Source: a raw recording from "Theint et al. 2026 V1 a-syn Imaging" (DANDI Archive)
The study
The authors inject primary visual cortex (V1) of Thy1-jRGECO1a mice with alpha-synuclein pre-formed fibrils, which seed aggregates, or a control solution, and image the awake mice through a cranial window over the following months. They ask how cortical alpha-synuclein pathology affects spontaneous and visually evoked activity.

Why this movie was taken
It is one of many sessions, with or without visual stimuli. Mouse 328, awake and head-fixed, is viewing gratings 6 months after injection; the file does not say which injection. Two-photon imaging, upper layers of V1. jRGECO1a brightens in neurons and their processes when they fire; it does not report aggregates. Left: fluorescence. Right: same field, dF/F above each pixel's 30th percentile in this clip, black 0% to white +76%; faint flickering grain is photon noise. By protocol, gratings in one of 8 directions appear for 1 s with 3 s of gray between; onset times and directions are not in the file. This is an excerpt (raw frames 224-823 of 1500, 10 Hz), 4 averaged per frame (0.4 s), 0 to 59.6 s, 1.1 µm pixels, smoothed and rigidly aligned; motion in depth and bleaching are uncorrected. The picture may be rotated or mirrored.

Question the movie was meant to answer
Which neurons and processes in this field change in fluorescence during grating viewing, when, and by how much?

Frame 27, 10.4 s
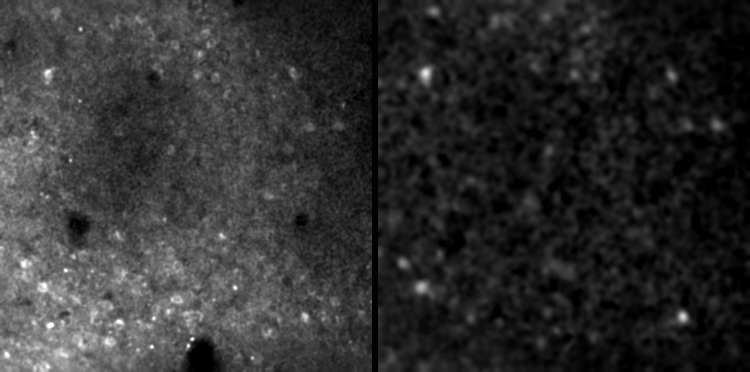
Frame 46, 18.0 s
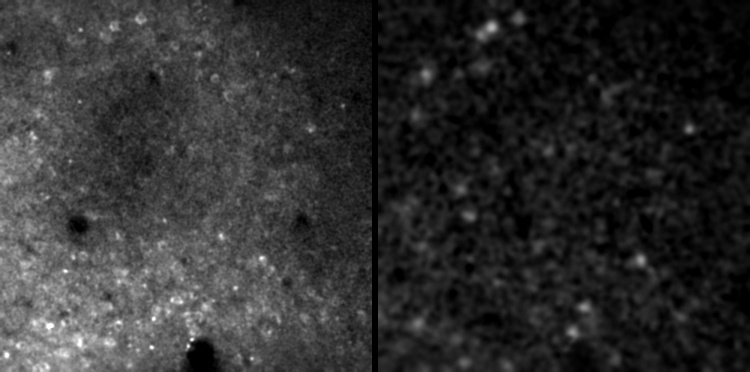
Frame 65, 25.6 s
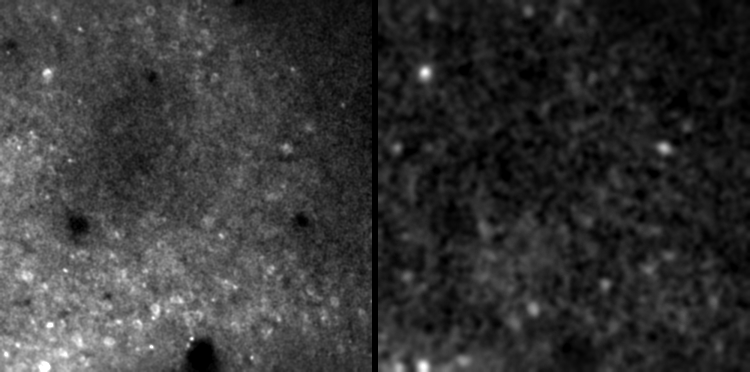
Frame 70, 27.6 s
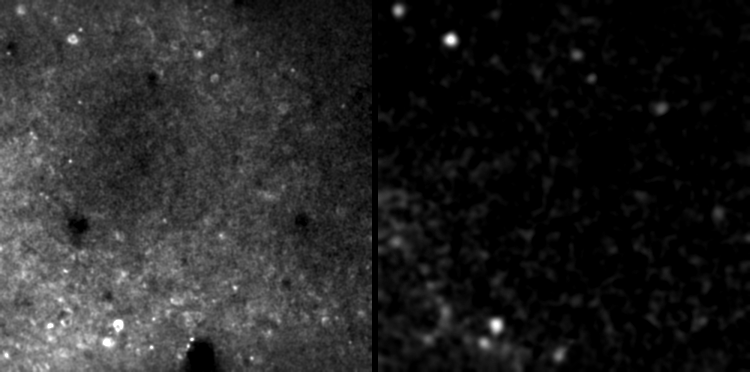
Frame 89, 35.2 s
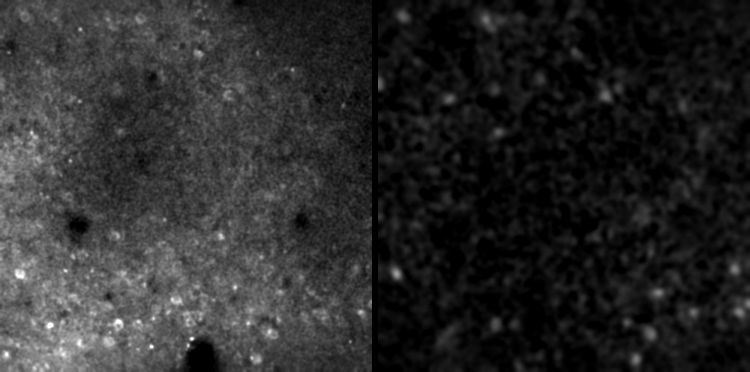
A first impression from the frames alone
Small ensembles seem to return after 32 s, which is eight 4 s cycles. Several frames 32 s apart show sites at the same positions. A cell-rich pair is raised at 13.6 and 45.6 s. Three cells beside the large vessel are raised at 18.0-18.4 and 50.4 s. The mid-field cell and a cell near the cell-rich edge are raised at 22.0 and 54.4 s, and three scattered cells at 10.4 and 42.4 s. The notes record two sites at 25.6 and 57.6 s. Neuropil at 13.6 and 45.6 s also matches, raised in the cell-rich zone and dark elsewhere. By protocol, eight directions at 4 s each take 32 s, so a fixed direction order would produce this and direction preference could be read up to an unknown offset. If the order was shuffled, exact ensemble repeats would need another explanation. Caution: I picked the pairs by eye, cells locked to 4 s can recur at any multiple, the mid-field cell also fires at 46.0 s, and 20.4 versus 52.4 s does not match.

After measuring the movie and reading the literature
Cell groups return 32 s later in one mouse
In one recording of mouse visual cortex, small groups of neurons tend to light up again 32 seconds later, most simply because the eight moving-stripe patterns were shown in a fixed order that takes 32 seconds to repeat, although the order itself could not be checked.

The test that would decide the cause, comparison with the stimulus log, could not be run. What follows is a measured recurrence and an inferred explanation.

Neurons in visual cortex prefer particular motion directions. If eight directions come one every 4 s in a fixed order, each returns every 32 s with its preferred cells.

In this movie, 5 of 7 testable trial pairs 32 s apart are mutual best matches. Among 210 soma-sized sites, picked without reference to timing, activity resembles itself at all multiples of 4 s but most at 32.0 s (r .168; others up to 40 s .027-.093). With each cell's average 4 s response removed, eight trials is the only positive lag among 1-11 (corrected p .0003-.0007). Different trials' similarities also repeat modulo eight (r .52, p .003). Thirty-two of 210 sites repeat strongly by themselves, against 5-18 at other multiples, so this is a minority. An unselected grid also puts lag 8 first, weakly without detrending (p .008). Shift, brightness and repeated frames do not explain it. Four-frame averaging samples all multiples of 4 s alike, and the same processing gives no peak on black screen; the excerpt's main cost is that only seven pairs exist.

The reader's examples are mixed: the 10.4/42.4 s (14 shared cells) and 22.0/54.0 s (10) groups are specific to 32 s; the 13.6, 18.0 and 25.6 s pairs are not; 20.4/52.4 s fails. The neuropil match is not supported.

Three of three black-screen movies, two of this mouse but at earlier months, lack the peak. Of two other grating movies, one is suggestive but rests mostly on one trial pair, and the other peaks at 24 s instead. Mod-8 consistency fails in both. The claim is therefore limited to this session.

A fixed order is my best explanation (about 87%). Fresh shuffling in each block would give five or more same-direction pairs of seven in 0.13% of simulations. Two facts sit less well: two pairs do not match best, and trials 16 s apart, which share orientation in a simple ascending order, are the least alike multiple. The order may be scrambled but fixed, or cells strongly direction-selective; neither was tested.

The record does not state the order and the paper could not be opened. The nearest paper opened, PMC9789112, used a fixed eight-direction order in mouse V1, so the biology is ordinary. What remains is a note on hidden stimulus structure. The injection group is unknown, so it says nothing about alpha-synuclein.

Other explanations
1. Order re-shuffled in each block of eight, with matches by chance: about 6%. For: common practice, and two other grating movies lack a firm 32 s peak. Against: simulated block shuffling gives 0.9 of 7 same-direction pairs on average and 5 or more in 0.13% of runs, though equating mutual best match with same direction is an assumption.

2. Intrinsic 32 s rhythm or ensemble replay unrelated to the stimulus: about 2%. Against: exactly eight trials, sharp peak, none on black screen in the same mouse. Those sessions were 1 and 2 months after injection, not 6, so they are not perfect controls.

3. Learned expectation of a fixed sequence adding to the evoked response: about 3%. Not separable here and not needed.

4. Motion, focus, brightness, averaging, excerpting or repeated frames: about 2%. Against: regression leaves r .164; no repeated frames. The 4-frame average makes a 4 s trial exactly 10 frames, so all multiples of 4 s are sampled alike and 32 s is not favoured; the same processing gives no peak on black screen.

5. Eye-picked pairs from generic 4 s locking: rejected for the population, but sufficient for three of the reader's pairs, 13.6, 18.0 and 25.6 s.

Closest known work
Nearest, PMC9789112 (opened): awake mouse V1, two-photon imaging, 8 grating directions "presented in sequential order (0, 45, ... 315 degrees)" with gray between. Same: a fixed eight-direction order is published practice, which implies returns every eight trials. Differs: GCaMP6f, 4 s gratings, 10 s gray, Shank3 mice; in the passages returned, order was not inferred from activity. What is left as new is only a technical note: this recording's hidden order appears to have an eight-trial period.

PMC6181368 (opened): tuned V1 responses of Thy1-jRGECO1a mice to 8 directions; same line type; anesthetized; no lag analysis seen.

PMC9981605 (opened): rotating versus random grating orders in mouse V1; bears on expectation; no eight-trial cycle.

PMC10849505 (opened): trained ABCD grating sequences in V1; bears on sequence learning; 250 ms elements over days.

PMC8643497 (opened): alpha-synuclein fibril model, somatosensory cortex; no gratings in the passages returned.

PMC8397766 (not opened, abstract): grating responses stable across sessions.

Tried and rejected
Averaging six frames per trial gave no 8-trial effect in rec_16236006 (p = .30); keeping within-trial timing gave a weak one that mostly rests on one pair. In rec_16235702 the best lag is 24 s, dominated by trials 7 and 13 (r .36); not interpreted. Neuropil repetition at 32 s was not supported. Without detrending, the unselected grid gives a weaker result here (p = .008) and none in rec_16236006 (p = .96). Direction order was not recovered. Power: 12% of this movie's cells still pick lag 8 in 93.5% of draws, so the method finds the effect where tuning is comparable; whether tuning is comparable in the other mice is unknown. Not run: the stimulus log, all 1500 raw frames (only the 600-frame excerpt was available), and depth motion.

